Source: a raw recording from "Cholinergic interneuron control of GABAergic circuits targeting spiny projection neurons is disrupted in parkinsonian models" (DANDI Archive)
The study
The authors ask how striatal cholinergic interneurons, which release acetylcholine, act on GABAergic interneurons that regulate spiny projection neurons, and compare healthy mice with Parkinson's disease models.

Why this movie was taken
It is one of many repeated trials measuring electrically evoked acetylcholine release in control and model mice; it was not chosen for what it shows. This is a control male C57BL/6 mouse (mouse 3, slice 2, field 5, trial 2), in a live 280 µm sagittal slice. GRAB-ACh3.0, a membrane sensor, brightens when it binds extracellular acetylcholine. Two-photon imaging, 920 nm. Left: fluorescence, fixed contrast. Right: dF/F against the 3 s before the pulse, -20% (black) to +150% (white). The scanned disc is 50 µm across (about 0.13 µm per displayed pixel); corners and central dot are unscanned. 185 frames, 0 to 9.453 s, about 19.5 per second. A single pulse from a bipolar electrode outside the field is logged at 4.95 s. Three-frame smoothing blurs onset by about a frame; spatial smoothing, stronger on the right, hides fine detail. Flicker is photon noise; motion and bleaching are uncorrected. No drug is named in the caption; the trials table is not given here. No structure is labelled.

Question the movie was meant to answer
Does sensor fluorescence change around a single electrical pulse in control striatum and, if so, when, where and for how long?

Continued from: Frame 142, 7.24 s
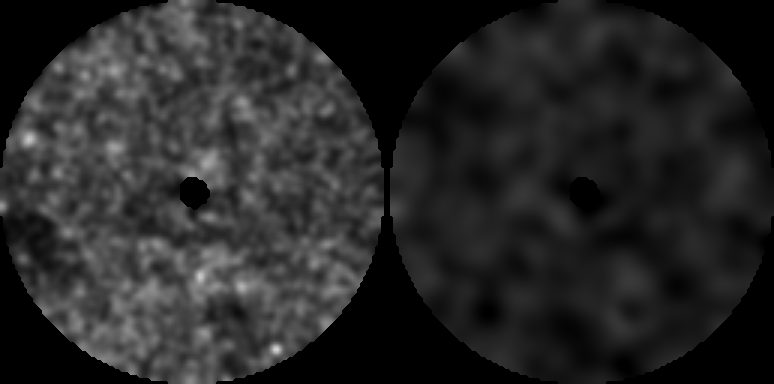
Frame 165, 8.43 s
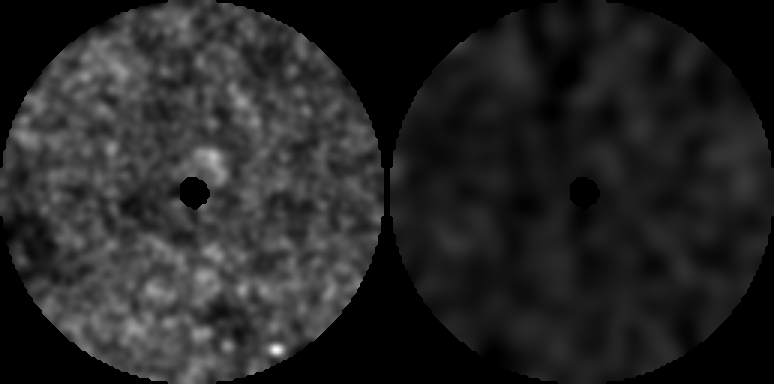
The neuropil stays near its resting acetylcholine level until about 3.5 s after the pulse, so the single stimulus has triggered no delayed release that GRAB-ACh3.0 can resolve. dF/F averages about -3 to -5%, continuing a slow decline that bleaching could explain. A patch near the rim reaches perhaps +20 to 25% at 7.65 s but is gone by 7.81 s, and a dip against the centre at 8.22 s has filled by 8.43 s. Neither is large or persistent enough to separate local release, or a local fall in acetylcholine, from photon noise.

A near-steady baseline does not show that the varicosities have recovered their capacity to release. From other work, muscarinic M2/M4 autoreceptors inhibit the presynaptic calcium channels that drive release (PMC6587740); only a second pulse would test whether they still restrain it here. The early patch still has no counterpart, so if it was spontaneous release, such events are rare in this field.

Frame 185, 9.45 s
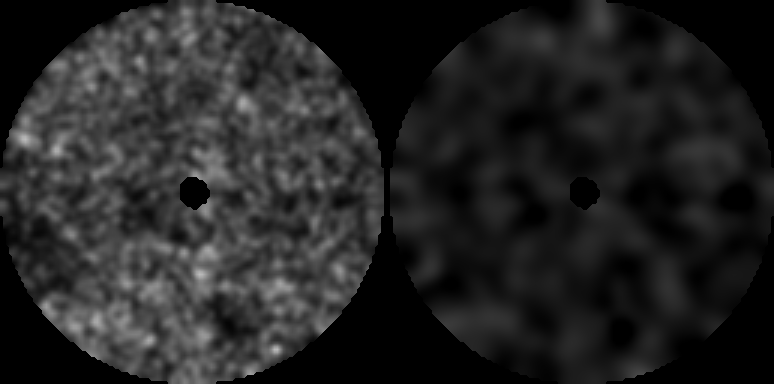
The neuropil ends the recording near its resting acetylcholine level, 4.5 s after the pulse, with no delayed or repeated release. GRAB-ACh3.0 averages about -4 to -5% dF/F, as expected from slow bleaching over the whole recording. The coarser light and dark patches at 9.45 s are probably noise, since smoothing has fewer frames to average at the end.

The large dim area looks like a rounded outline roughly 10 µm across from 8.79 to 9.30 s, which would suit a cell body excluding the membrane sensor, though a vessel is possible. The small bright spot varies only within its earlier flicker, giving no sign of a focus shift.

In this trial, one pulse raised acetylcholine across most of the field; the signal peaked within about 80 ms, fell with a time constant near 200 ms and was within a few percent of baseline by about 650 ms. Cholinergic axons are the likely source, but their recruitment, autoreceptor control and effects on GABAergic interneurons remain untested here.

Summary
Cholinergic interneuron axons, the likely source here, release acetylcholine into striatal neuropil, while acetylcholinesterase and diffusion remove it. GRAB-ACh3.0 reports the balance, slowed by its own binding and unbinding; steady tonic transmitter is hidden in the baseline. The tissue was mostly at rest before the pulse, except for a patch about 10 by 13 µm that rose and fell between about 0.3 and 0.8 s, with a faint rise of about 4 points across the rest of the field; it was probably spontaneous release.

The pulse at 4.95 s probably fired many axons together. The signal rose over most of the field at 4.93 s (4.88 s being its smoothed leading edge) and averaged +54 to +57% dF/F at 4.98 to 5.03 s, while two dim areas responded little. It fell to about 40% of its peak by 5.19 s, with a time constant near 200 ms, and was near +2% by 5.60 s. No second wave or slow tail followed up to 9.45 s, so release was probably brief and clearance effective throughout the neuropil. A slow decline of about 9 points over the whole recording, under way before the pulse, is probably bleaching.

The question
Yes: fluorescence rises around the pulse and then recovers, and the movie answers this clearly for this one trial. Frames at 0.00 and 3.24 s show rest. Frames from 4.93 to 5.03 s show the rise across nearly all the neuropil, in the fluorescence as well as in dF/F. Frames from 5.09 to 5.60 s show the decay, and 9.45 s shows a return to within about 5% of baseline.

The response lasts about half a second. Where is answered only partly: the signal is widespread but uneven, and release sites are not resolved. The centre brightens and fades about a frame before the rim, but other recordings of the study also brighten centre-first, so this is probably the order of scanning, not spreading transmitter. Smoothing prevents onset timing finer than about a frame. One trial without drugs cannot establish whether axons were excited directly, or how control and Parkinson's model mice differ.

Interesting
First, the early patch averaged +42% at 0.41 s, and about +60% at its brightest, without stimulation. It could be local release from a few varicosities of a spontaneously firing interneuron. Confidence is moderate: it happened once, but it was about twelve times the local flicker, the tissue neither moved nor blurred, and it decayed (about 170 ms) like the evoked signal in the same place. Long unstimulated recordings with and without tetrodotoxin or a muscarinic antagonist that blocks the sensor would test it.

Second, peak size differed between places: one rim zone averaged near +117% while most neuropil reached about +57% and the dim areas about +10%. Denser varicosities could explain the strong zone, but so could more responsive sensor or less background. Confidence in a biological cause is low; averaging repeated trials in this field, scaling each place by its response to saturating acetylcholine, and labelling cholinergic axons would separate these.

Third, no field-wide undershoot beyond the slow decline followed the response. Interneurons may not have paused, or tonic acetylcholine may be too low for the sensor to show its loss; a dip of only a few percent would be hard to tell from bleaching. Confidence in the absence of a large dip is moderate, in either explanation low. Recording interneuron firing during imaging, and measuring the drop under a muscarinic antagonist, would separate them.

